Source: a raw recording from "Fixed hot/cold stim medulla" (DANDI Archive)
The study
Two-photon calcium imaging in live larval zebrafish while the water flowing past them is warmed and cooled, to ask how medulla (hindbrain) neurons represent hot and cold.

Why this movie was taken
It is one of many optical planes recorded one after another, each during its own run of the same roughly 18 min temperature sequence, to sample neurons across the hindbrain. The larva is 5 days old, nac -/-, Elavl3-H2B:GCaMP6s: the indicator sits in neuronal nuclei, so each small spot is a nucleus that brightens when its neuron is active. One grey panel aimed at the medulla; neighbouring regions may be included. 171 frames, 0-1068 s, each a 6.3 s average of 15 raw frames; 0.893 µm pixels. Approximate temperatures: 24.5 °C at start; cooling 27-77 s to 18.6; warming in stages to 32.5 by 223 s, held near 31.5 to 311 s; cooling to 18.1 by 412 s, held to 499 s; 24.5-24.8 at 544-623 s; 31.2 at 661-730 s; cooling to about 25 by 811 s and 18.4 by 921 s; 27.6 at 1008 s, 24.6 at 1051 s, 28.4 at end. Averaging hides fast events; photon speckle remains, contrast is fixed, and drift and bleaching are uncorrected.

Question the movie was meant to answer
Does nuclear fluorescence in this plane change with water temperature, and if so, in which cells and when?

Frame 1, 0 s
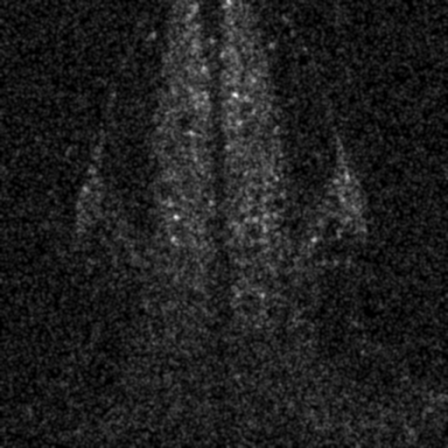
The larval hindbrain holds its neurons in two columns on either side of the midline. Because the H2B tag confines GCaMP6s to nuclei, cell-body territory glows as fine grain, while axons and dendrites stay dark. The dark bands beside the columns are therefore probably neuropil or fibre tracts, and the paired lateral wedges are further groups of neurons whose identity this plane alone cannot settle.

In larval zebrafish, trigeminal and other somatosensory neurons sense skin temperature and carry it into the hindbrain. Other work has found hindbrain cells there that follow temperature itself, its rate of change, or only warming or cooling, and that help shape swimming. When such a cell fires, calcium enters and spreads to the nucleus, so GCaMP6s reports a smoothed, delayed version of its spiking. The coming cold and hot steps should separate these types. A uniform brightness change would be weaker evidence, since temperature also alters the indicator and can shift the tissue.

At 24.5 °C, before any cooling, most neurons are dim, with a few bright nuclei scattered through both columns and the lateral groups. These cells may be spontaneously active or simply rich in indicator; a single noisy frame cannot tell which, so it serves as the baseline.

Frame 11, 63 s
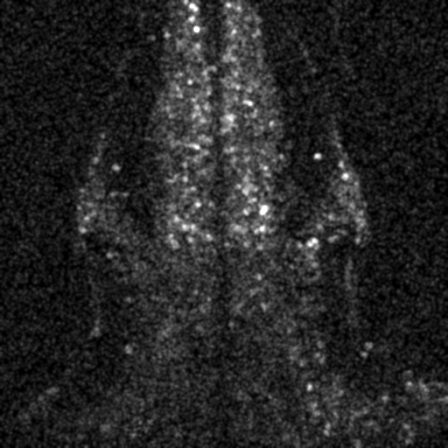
Cooling is recruiting hindbrain neurons in both columns. Through 31 s the columns stay dim, and most nuclei bright at 0 s fade by 13 s, which favours brief activity, or a small settling of the plane, over steady indicator richness. At 25 s, before the cold ramp, a dozen nuclei in one lateral group and several in the other flare together and have mostly faded by the next frame, so this bilateral event is probably spontaneous or tied to a movement rather than to temperature. At 44 s, near 22.5 °C, a few nuclei in the wide part of one column light up. They strengthen by 50 s, and by 63 s, near 20 °C, many nuclei in both columns are bright, as is an isolated cell in the dark band on each side. The lateral groups gain less.

This patchy build-up suggests calcium entry in a cold-driven subset, probably through skin thermosensory input, with the gradual rise partly reflecting slow nuclear signals. Cold-evoked swimming or arousal could recruit some of these cells too. Cooling can itself brighten the indicator, and newly visible spots lateral to the tissue beyond the columns' wide ends hint at a plane shift, so part of the widespread gain may not be firing. Rate-coding and temperature-coding cells cannot be separated until the temperature turns.

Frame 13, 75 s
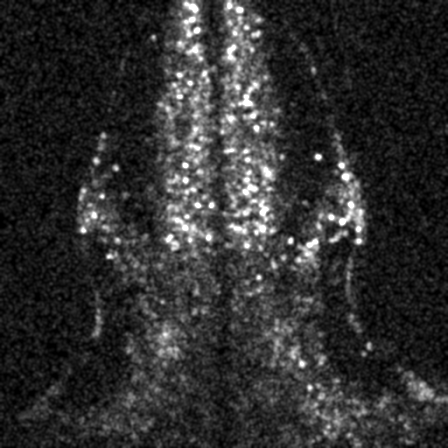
Cooling now engages neurons well beyond the first subset. As the water nears 18.6 °C, cells already bright at 63 s mostly stay bright or strengthen, and many more nuclei join along both columns at 69 s and especially at 75 s. The lateral groups, which had lagged, now brighten on both sides, more strongly on one, and the dim tissue beyond the abrupt column ends develops paired patches. The columns taper away from this broader tissue, so their narrow ends probably point toward the spinal cord and the abrupt ends, where the first cold-recruited cells lay, are rostral.

Sustained cold drive spreading through hindbrain circuits, plus nuclear calcium accumulating behind spiking, could explain this staggered recruitment. Arousal or swimming could add to it. However, because almost every cell-rich region gains, cold-enhanced indicator fluorescence or a small focus shift probably contributes. The isolated cells beside the columns keep their positions, arguing against large sideways movement but not a depth change. The coming warming will test reversibility.

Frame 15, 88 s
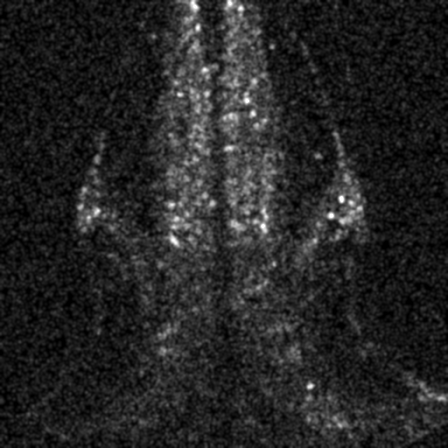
Most of the cold-recruited neurons lose activity as soon as the water turns from cooling to warming. Many column nuclei dim by 82 s and more by 88 s, as do the isolated cells beside the columns and much of the lateral groups. Calcium is probably being cleared from these nuclei as firing drops. The fall does not separate the coding schemes: the water has already rewarmed from 18.6 to about 21 °C by 88 s, and the column signal is back near the level it had at about 20-21 °C on the way down. Cells that track cold itself would therefore dim too, with a short nuclear lag, as would cells driven by falling temperature or by a swim or arousal episode that has ended.

The decline is not uniform. In the stronger lateral group, one nucleus stays bright while a neighbour brightens as others fade, and a rostro-lateral cell also persists. These could be tonic cold cells or early warming responders. The loss, about a third of the column signal for some 2 °C, is steep for a direct temperature effect on the indicator alone. However, the thin lateral strands and diffuse tissue dim too, so a depth shift may exaggerate it.

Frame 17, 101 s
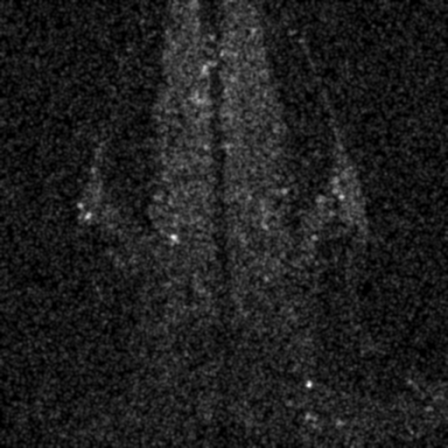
Most of the remaining cold-phase activity is lost as warming proceeds. Nuclei across both columns fade sharply by 94 s and stay dim at 101 s, with the water near 23.6 °C, as does much of the stronger lateral group. That fits loss of cold drive and calcium clearance: the bright nuclei lose about half their signal in 6 s, fast but not beyond a nuclear calcium reporter, since nuclear GCaMP3 falls by half in roughly 2 s in cultured cells (PMC4244806) and GCaMP6s is slower. By 101 s, though, the abrupt column ends have blurred, the columns look broader, and small spots appear beside one column where the isolated cell has vanished. The plane has therefore probably shifted in depth, so some neurons may have left view rather than gone silent.

A few cells outlast the loss: one at a column's rostral end, two in the weaker lateral group, and the isolated rostro-lateral cell. They could be tonically active or indicator-rich. The lateral nucleus that brightened at 88 s has faded, which weakens the idea that it is a sustained warming responder.

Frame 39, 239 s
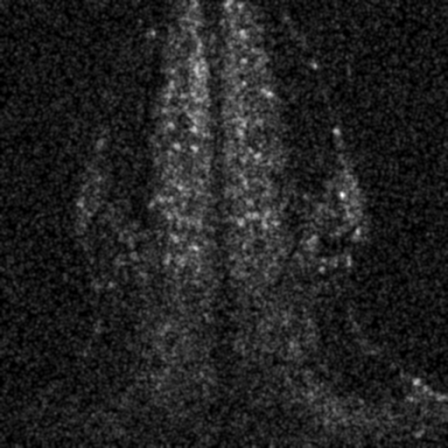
Heat recruits neurons along both columns, but in bursts rather than as a held response. Through most of the stepwise climb from the cold the columns stay dim, with only brief activity, such as nuclei between one column and the stronger lateral group at 119 s. One nucleus at the outer edge of the stronger lateral group does follow the first warming step: it appears at 151-157 s, is brightest at 163-170 s near 29 °C, and weakens through the slight cooling and renewed warming that follow. It stays in one place, so it could be a warming-driven cell. At 214 s, near 31 °C, many nuclei brighten on both sides, with cells in the stronger lateral group and its strand.

Most are dim again at 226-232 s, when the water is at its hottest, and a similar number are bright at 239 s. Activity that lapses at peak heat does not look like tonic temperature coding; intermittent heat drive, swimming or arousal fits better.

Warming generally dims GFP-based indicators, so a direct temperature effect is unlikely to cause the gain. However, the abrupt column ends sharpen again, and the rostro-lateral cell disappears by 170 s. Depth changes may therefore shape the bursts and prevent confident matching of these neurons to the cold-recruited ones.

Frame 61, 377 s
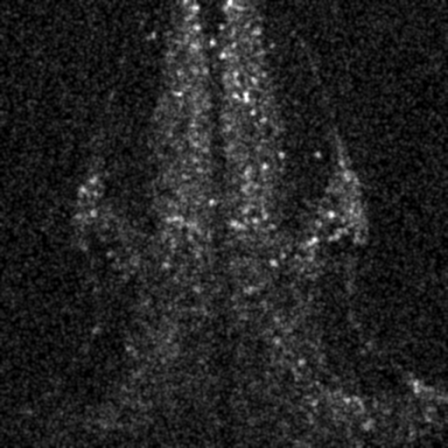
Renewed cooling recruits a patchy set of neurons, while the heat-phase activity has stayed unstable. Still in hot water, most column nuclei dim by 264 s, partly recover at 283 s, including a cell pair at one column's edge, and fade again by 308 s. Adaptation, intermittent arousal or swimming, or depth shifts would all fit such activity at constant heat.

Once cooling starts, a few nuclei at the narrow, probably caudal, end brighten by 333 s, near 28.5 °C. More join by 352 s, including a close pair farther along one column, then many by 377 s, especially in one column and both lateral groups. The first responses come while the water is still well above 24.5 °C, favouring sensitivity to falling temperature over a fixed cold threshold. An isolated cell beside one column also lights up, in the same place as the one active in the first cooling.

The sparse, lopsided gain resembles firing more than an indicator-wide cold effect, though depth may contribute. Nuclei along the abrupt column ends stay bright in both phases, so they are poor temperature reporters.

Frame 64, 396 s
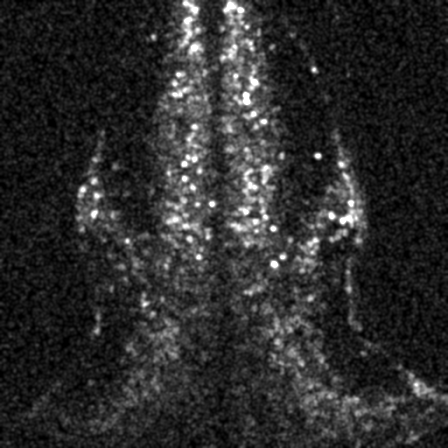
Cold drive has now turned patchy recruitment into a surge across both columns. Little changes by 383 s. At 390 s two cells just rostral to one column's abrupt end flare, and by 396 s dozens of nuclei brighten on both sides, with cells in both lateral groups. If the ramp is roughly steady, the water is near 20-21 °C, close to where many cells joined the first cooling. The two ramps began from different temperatures but fell at similar rates, so the shared point suggests a cold threshold acting alongside sensitivity to falling temperature. My 377 s preference for falling temperature probably fits only the earliest responders. Threshold-triggered swimming or arousal could also synchronise the surge.

The gain is not uniform: the isolated cell beside one column strengthens while its neighbour at the column edge, brightest at 383 s, fades. However, the thin lateral strands and diffuse rostral tissue also sharpen without sideways movement, so a depth shift or cold-brightened indicator probably adds to it. The coming cold hold should show what persists.

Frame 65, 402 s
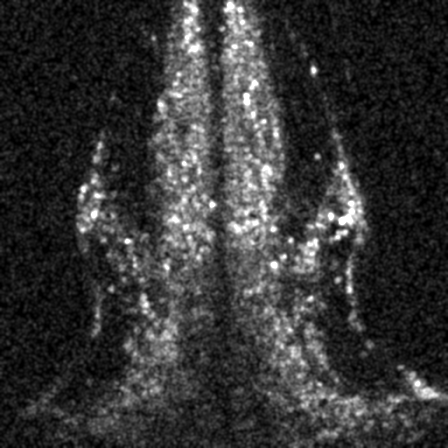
The cold surge keeps growing. As the water reaches about 19.4 °C, signal rises by roughly a fifth to a third across both columns within one 6 s step, by a third in the lateral groups and by two fifths in the rostral tissue. The nuclei that stood out at 396 s mostly keep their brightness, only about one in ten losing more than a fifth, but many now merge into a brighter surround as the columns fill with moderate signal and widen laterally. Broader recruitment of dimmer neurons, including some just out of focus, would produce this; cold-evoked swimming or arousal could contribute.

One clear exception is the isolated cell beside one column, which loses much of its brightness while its surroundings gain. It may respond to an earlier part of the cooling, or may be slipping out of the plane.

A cell at the midline edge, the pair near one column's abrupt end and the brightest nuclei of both lateral groups persist in place, and a cluster medial to the stronger group brightens. These remain candidates for cold drive. Cold-brightened indicator and a small depth change could add to the diffuse gain.

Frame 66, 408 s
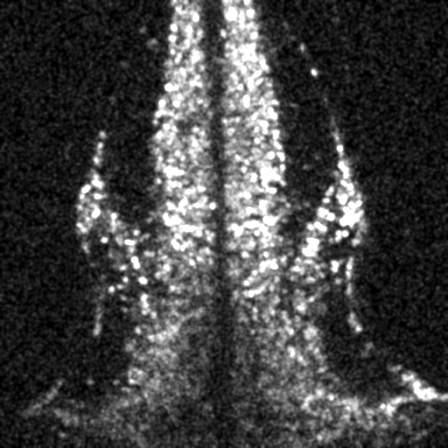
Near the end of the cold ramp, neurons throughout both columns and lateral groups become much brighter within one 6 s step, reaching the strongest activity so far. Strong cold drive spreading through hindbrain circuits, or a cold-evoked swim or arousal, could produce this. Recruitment also peaked late in the first cooling, which supports a link to cold, although a movement repeated at the same stage would recur too.

Firing alone does not explain the change. Nuclei line up sharply along the column edges and the medial margin of the stronger lateral group, the overall pattern of bright nuclei changes far more than in the preceding steps, and the faint isolated cell beside that column disappears. The bright cell farther along the lateral strand and the midline-edge cell stay in place, so the optical plane has probably moved in depth with little sideways motion. Cold-brightened indicator may add to the gain. The cold hold should reveal which cells stay active.

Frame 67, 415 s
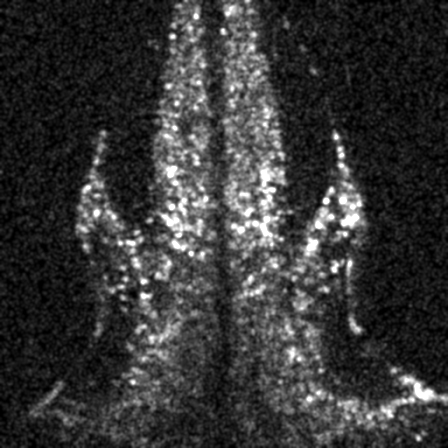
Many column neurons lose signal just as cooling gives way to the cold hold, the bright nuclei dropping by about a third. The narrow, probably caudal half of both columns dims most, while cells near the abrupt ends and in both lateral groups stay relatively bright. The first cooling ended similarly, but there warming had begun; here the water is still near 18 °C, so warming cannot explain the loss. That favours sensitivity to falling temperature, adaptation or the end of a swim or arousal episode over sustained cold coding, and argues against cold-brightened indicator as the main source of the 408 s peak.

One frame is weak evidence, however. A drop of this size within 6 s is compatible with nuclear calcium clearing, but the bright cell far along the lateral strand nearly vanishes while nearer strand nuclei sharpen, so depth has probably changed again. The persistent nuclei by the abrupt ends were also bright in heat, so they are not clear cold-tonic cells.

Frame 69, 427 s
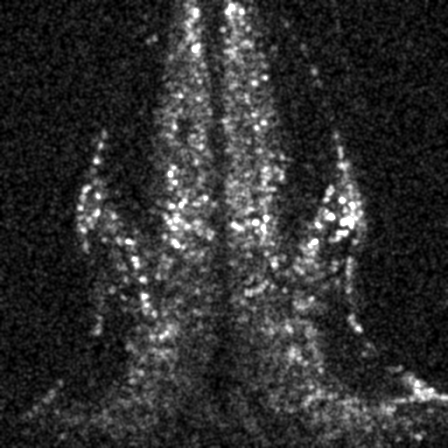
Neurons along both columns keep losing signal although the water is still near 18 °C, so most of the cold-ramp response does not last into the hold. From 415 to 421 s the same nuclei stay recognisable in place while many dim together, as expected when firing falls and nuclear calcium clears. That makes the drop noted at 415 s less likely to be purely a depth shift, and favours adaptation, sensitivity to falling temperature or a fading swim or arousal state.

Some cells hold out: the core of the stronger lateral group stays bright, as do nuclei just rostral to the abrupt column ends. The lateral core is the better candidate for sustained cold drive, since the column-end cells were also bright in heat.

By 427 s, a few nuclei brighten at the narrow end and mid-column, perhaps late cold responders. However, a string beside the weaker lateral group sharpens as scattered neighbours vanish, so some of these cells have probably just entered the plane.

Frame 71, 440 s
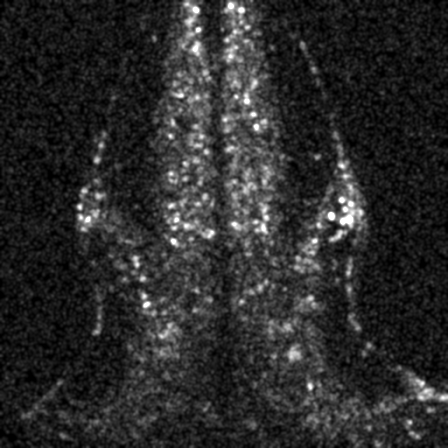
Neurons near the abrupt, probably rostral, column ends keep losing activity in the cold hold, and the stronger lateral group is now starting to follow. The decline is stepwise, with many column-end nuclei dimming in place from 427 to 433 s and again by 440 s, as expected if firing is adapting and nuclear calcium is clearing. The lateral core held steady from 415 to 427 s while the column ends fell, but has since lost about a seventh of its signal, nearly as much as they have. Its brightest nuclei exceed the display range, so more of its decline may be hidden. It remains a candidate for slower or more sustained cold drive, although indicator-rich nuclei would look the same.

A few nuclei in the caudal half of one column also persist or brighten, as does one at the midline edge of the other's abrupt end; these could be late cold responders.

Depth has probably changed too: the lateral strands extend farther caudally as thin lines, an isolated cell reappears between one column and the stronger lateral group, and that group's medial margin fades. Some losses, including the string beside the weaker lateral group, may therefore be cells leaving the plane.

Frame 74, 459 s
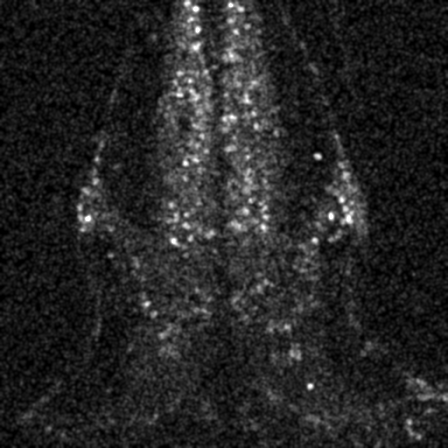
The core of the stronger lateral group is now losing activity too, although the water should still be near 18 °C. Its clustered nuclei dim in place through 452 and 459 s, consistent with adapting firing and clearing nuclear calcium, so the sustained cold drive I favoured at 440 s now looks more like a slowly fading response. One nucleus at its medial side stays fairly bright.

The isolated cell between this group and the column does the opposite: still faint at 446 s, it brightens strongly by 452 s and stays bright at 459 s without moving sideways. A similarly placed cell lit up in both coolings, so this could be a late or intermittent cold response. Spontaneous firing is also possible.

Depth remains a rival explanation for both changes, because the lateral strands and diffuse rostral tissue fade together. Yet nuclei at the abrupt column ends and the bright rostro-lateral cell persist, so the whole plane has not been replaced.

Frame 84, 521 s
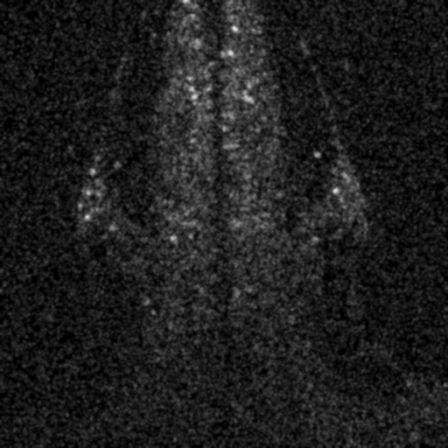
Cold-phase activity collapses as the water begins to warm from 18 °C, ending a plateau that had lasted through the second half of the hold. From 446 to 496 s the narrow, probably caudal half of both columns stops declining and keeps well above its quiet level, with nuclei along both columns still bright at 490 s, while the rostral half and lateral groups settle more slowly. The losses through 440 s were therefore an early decay onto a sustained component. A transient response near the end of cooling plus steadier drive while the water stays cold would explain both, though arousal could also prolong activity.

Once warming starts, many recognisable nuclei weaken from 490 s through 509 s and are mostly lost by 515-521 s, near 21 °C, as expected if cold drive is falling and nuclear calcium is clearing. The plane also wavers: the pattern of nuclei at 503 s differs from its neighbours, and a curved cell cluster seen at 471-490 s returns at 509 s.

The isolated cell beside one column stays bright through the late hold, peaks near 490-496 s and is dim by 521 s, almost in place. It is now a better cold candidate, though its late onset needs explaining.

By 521 s the abrupt column ends blur, the rostro-lateral cell vanishes and a different lateral nucleus stands out, resembling the first rewarming at 101 s. Warming-linked tissue movement therefore probably exaggerates the loss.

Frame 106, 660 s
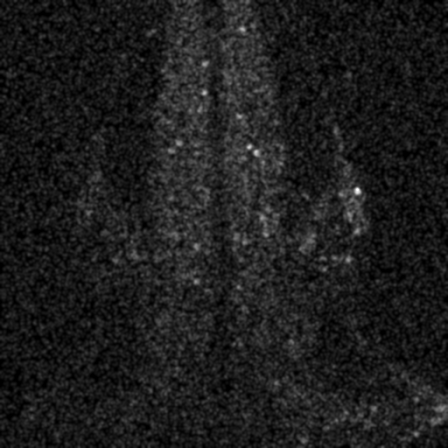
Neurons settle into sparse activity at neutral temperature, and the second warming then sets off a brief burst. At about 24.5 °C, a handful of nuclei in the narrow, probably caudal, half of both columns are bright at 547 and 565 s. A pair in one column persists to 591 s, and most of these cells are dim by 616 s. Since the water stays near 24.5 °C, this looks like a lingering response to rewarming, spontaneous firing or arousal rather than temperature coding.

Few nuclei respond by 647 s on the new ramp. At 653 s, near 30 °C, many brighten in one 6 s step, mostly in one column and the stronger lateral group, and most have dimmed by 660 s. The heat burst at 214 s came at a similar temperature on a similar ramp, so a response to strong warming is plausible, although a heat-evoked swim would look the same. What remains at 660 s is a mid-column pair and one nucleus at the stronger lateral group's outer edge. That nucleus brightens steadily from 641 s in the place where one followed the first warming, making it a repeatable warm candidate. The weaker lateral group and both strands fade while spots appear rostral to the stronger group, so depth has probably shifted as well.

An isolated cell near the stronger group reappears at 591 s; it lies where the cold-hold cell was, so it is not a strict cold reporter.

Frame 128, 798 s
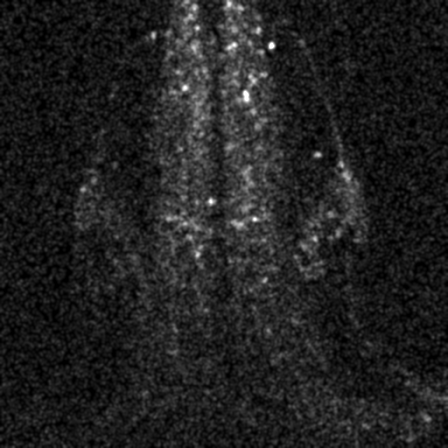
Falling temperature is recruiting neurons again, before the water is actually cold. During the hot hold, the mid-column pair from 660 s is gone by 685 s. The outer lateral nucleus fades more slowly, to about half by 691 s and to nothing by 704 s, although the water stays at 31 °C, so if it is heat-driven it adapts or follows warming. The narrow, probably caudal, half of both columns gains slowly by 704-735 s, still in hot water, so that early rise cannot be a response to cooling.

Once cooling begins, this caudal activity strengthens through 773 and 798 s. A pair farther along one column appears by 766 s, near 29 °C, and with a midline-edge cell grows stronger, while the isolated cell near the stronger lateral group appears by 792-798 s. At 26-29 °C these cells cannot need a 20-21 °C threshold, which supports rate sensitivity or release from heat for early responders; arousal remains possible. The pair lies where one lit up early in the previous cooling, so its response is repeatable.

The column ends and lateral strands look similar at 773 and 798 s, so a depth shift less readily explains the pair's in-place gain. Cells along the abrupt ends had already returned by 729 s, so they are not cooling-specific.

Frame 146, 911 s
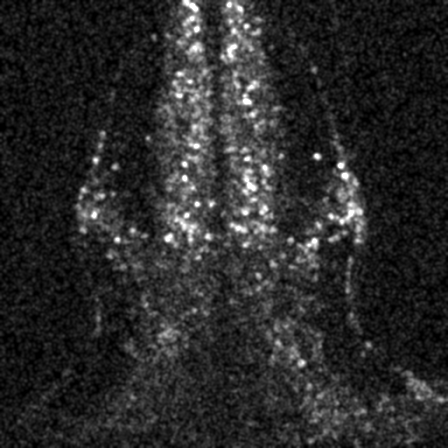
Hindbrain neurons fall quiet when cooling pauses and are then recruited en masse as it resumes toward the coldest water. The early cooling responders fade in place first: the bright pair in one column and the midline-edge cell are still strong at 817 s, about half as strong at 836 s and almost lost at 854 s, when both columns are nearly silent. Over this time the water only drifts from 25 to 24 °C, so their silence fits lost rate drive or adaptation.

Nuclei return from about 880 s, within roughly 10 s of renewed cooling and while the water is still near 23 °C. The first are in the narrow, probably caudal half and near one column's abrupt end; by 892-898 s both columns are active, and by 911 s bright nuclei fill both columns, both lateral groups and paired rostral patches. This third cold surge strengthens a repeatable cold-linked response, whether direct or through swimming or arousal.

The isolated cell near the stronger lateral group fades by 854 s and brightens again from 880 to 892 s in the same place, making it a stronger cooling-sensitive candidate, although its late cold-hold activity implies more than rate coding. The column ends blur and resharpen and the strands brighten, so depth shift or cold-brightened indicator probably exaggerates both changes.

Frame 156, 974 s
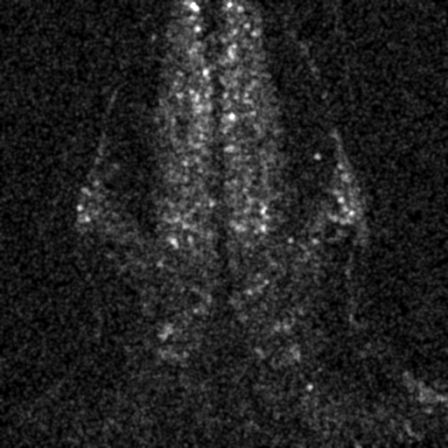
Cold-recruited neurons reach their peak as cooling ends and then fade, step by step, although the water stays cold. At 917-930 s both columns, the stronger lateral group and the paired rostral patches are brightest, and two cells just rostral to one column's end flare, then dim by 942 s. From 942 to 974 s many nuclei weaken in place. The water holds near 18 °C until 970 s, and by then the columns have already lost a quarter to a third of their peak signal, so rewarming cannot explain this decline. As in the previous cold hold, adaptation, loss of falling-temperature drive or a fading swim or arousal state fits better. The columns nevertheless remain well above their quiet level, so part of the activity outlasts the ramp.

The isolated cell near the stronger lateral group levels off early: it is near full brightness by 898-911 s, while the population climbs to 917-924 s, then weakens but remains visible at 974 s. It may be more sensitive to falling temperature than its neighbours, with a lasting component.

Some column-edge and lateral-core nuclei outlast the rest. Depth again contributes: a curved row of rostral cells and a single rostral nucleus sharpen by 955 s, and the column ends blur by 974 s.

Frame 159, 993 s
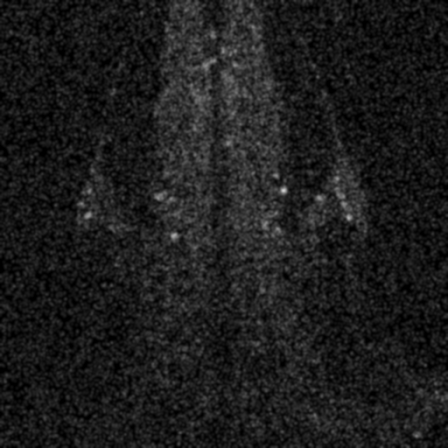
Rewarming completes the loss of cold-recruited activity, leaving both columns almost uniformly dim. Nuclei beside the midline weaken in place through 980 and 986 s before being lost by 993 s, as expected when firing has dropped and nuclear calcium is clearing. Most other column nuclei go faster, losing nearly half their signal between 980 and 986 s as the water passes from 19 to 21 °C. Clearance could be that fast if firing stopped abruptly, so a shared loss of cold drive is plausible.

The plane has also changed: the isolated cell near the stronger lateral group vanishes by 986 s, the rostral nucleus by 993 s, and a bright nucleus appears at that column's outer edge along with a few at the other's. Spots appeared beside a column in the same way at 101 s, so warming probably displaces the tissue in depth reproducibly, and the new nuclei need not be warming responders. The isolated cell's disappearance therefore cannot time the end of its cold response.

A nucleus at one abrupt column end and a few in both lateral groups stay visible, perhaps tonically active or indicator-rich.

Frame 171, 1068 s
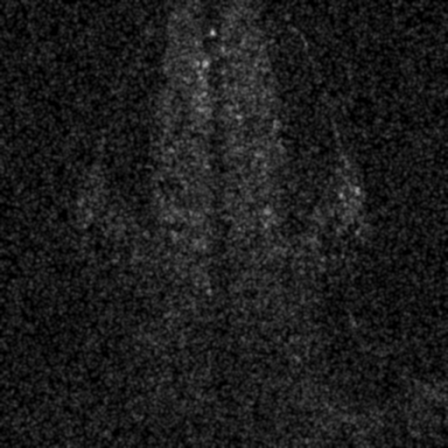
Milder cooling again recruits a limited set of hindbrain neurons. At 1005 s, near 27.6 °C, only a few nuclei stand out; by 1018 s most have faded. As the water heads toward 24.6 °C, midline-edge nuclei in the narrow, probably caudal, half brighten by 1030 s. At 1043 s a cluster flares near one column's abrupt end, and an isolated cell appears beside that column. This supports sensitivity to falling temperature well above 20-21 °C, although arousal remains possible.

The cluster and isolated cell are lost by 1055 s, fast enough to suggest a depth change as well as falling activity. Midline-edge nuclei persist to 1068 s despite rewarming, so they do not simply track cooling. A midline nucleus and two mid-column nuclei from 1005 s stand out again at 1068 s, in similarly warm water: warm responses or a recurring plane would both explain this.

Overall, activity in this plane is temperature-linked, most reproducibly to cooling, but depth shifts and possible movement prevent firm cell-by-cell tuning.

